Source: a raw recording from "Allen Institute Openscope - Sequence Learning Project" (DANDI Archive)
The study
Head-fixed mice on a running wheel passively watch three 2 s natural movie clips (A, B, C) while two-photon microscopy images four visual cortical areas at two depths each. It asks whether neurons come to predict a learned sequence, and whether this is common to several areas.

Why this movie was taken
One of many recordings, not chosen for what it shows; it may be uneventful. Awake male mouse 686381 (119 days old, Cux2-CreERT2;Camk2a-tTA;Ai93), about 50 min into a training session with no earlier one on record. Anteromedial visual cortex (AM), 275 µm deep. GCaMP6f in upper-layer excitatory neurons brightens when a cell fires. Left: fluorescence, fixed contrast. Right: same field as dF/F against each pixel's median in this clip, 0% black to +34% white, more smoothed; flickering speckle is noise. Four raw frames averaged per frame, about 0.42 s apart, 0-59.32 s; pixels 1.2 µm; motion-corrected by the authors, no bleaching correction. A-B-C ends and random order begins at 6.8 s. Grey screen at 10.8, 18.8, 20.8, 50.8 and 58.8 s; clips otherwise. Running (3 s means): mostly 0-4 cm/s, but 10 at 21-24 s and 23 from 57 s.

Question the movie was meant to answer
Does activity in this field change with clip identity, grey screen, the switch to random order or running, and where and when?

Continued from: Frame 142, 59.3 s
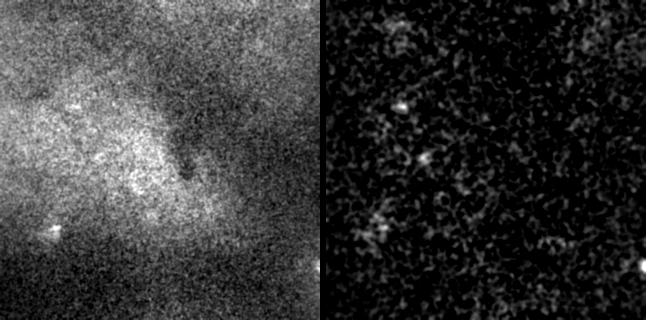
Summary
Upper-layer excitatory neurons in AM fire sparsely here, within a dense mesh of axons and dendrites whose fluorescence gives a diffuse glow. Spikes admit calcium, GCaMP6f binds it, and a cell usually brightens within one or two averaged frames and fades within about a second. Most neurons stayed quiet at any moment. Different cells fired strongly at 8.8, 12.2, 18.5 and 26.1 s, three lit together at 23.1 s near the end of a short run, an upper-right neuron burst at 30.7 and 33.7 s, and two neighbours fired at 47.1 s. One left-edge neuron fired at 5.5, 13.5, 47.5 and 49.6 s, each time 0.7–0.8 s into clip C. During fast running several sources appeared between 57.6 and 59.3 s. Meanwhile the diffuse signal followed the clips: strong in every B (25.7, 29.4, 35.3, 39.5 s), weaker in most Cs, brief in A, and usually low as A and C ended (28.6, 34.5, 48.4 s). Part of it may be screen light reaching the detector.

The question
Partly. Clip identity matters. The glow averaged about 4% above its usual level 0.3–1.3 s into B, 1.3% in C and nothing in A or grey, and the left-edge neuron fired in four of nine C presentations and in none of the other stimuli. The single-cell result is the better evidence for neural tuning, because the source of the glow is unproven. Grey had no consistent effect: a cell fired at 11.8 s, the glow climbed to 20.6 s and the field was subdued at 51.3 s. The switch to random order at 6.8 s produced no evident extra response; the first unexpected C brought a smaller rise than the ordered C, but once only. Running coincided with more active sources, about 1.8 per frame against 0.7 otherwise, at 21–24 s and after 57 s. With two bouts, both overlapping stimulus changes and possibly tissue movement, that is suggestive only. The glow did not track speed, being low at 58.5 s.

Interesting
First, the left-edge neuron fired at the same moment of clip C four times, before and after order was randomised, and missed five Cs. It may detect one scene feature unreliably, and the preceding clip did not obviously matter, since it followed B, grey, A and C. I am fairly confident of the selectivity, which was noticed after the fact in one minute; all C presentations of the session would test it.

Second, the clip-locked glow is almost equally large in dim and bright tissue: the brightest fifth of the field gains only about 1.15 times as much as the dimmest, though 1.6 times brighter, while the remaining fluctuations scale with brightness, about twofold. The same time course recurs in another AM session and in LM of this mouse. In V1 of another mouse it is similar but scales with tissue brightness, as visually driven neuropil should. Here I think leaked screen light contributes much of it, with neuropil beneath. Recording with the laser off, or imaging a calcium-independent label, would decide.

Third, the upper-right neuron burst at 30.7 s late in B and at 33.7 s in A, at different delays, while its neighbours stayed quiet. I am confident it fired twice, not why; it looks less tied to the clip than the left-edge cell. Repeated presentations and long grey periods would tell.

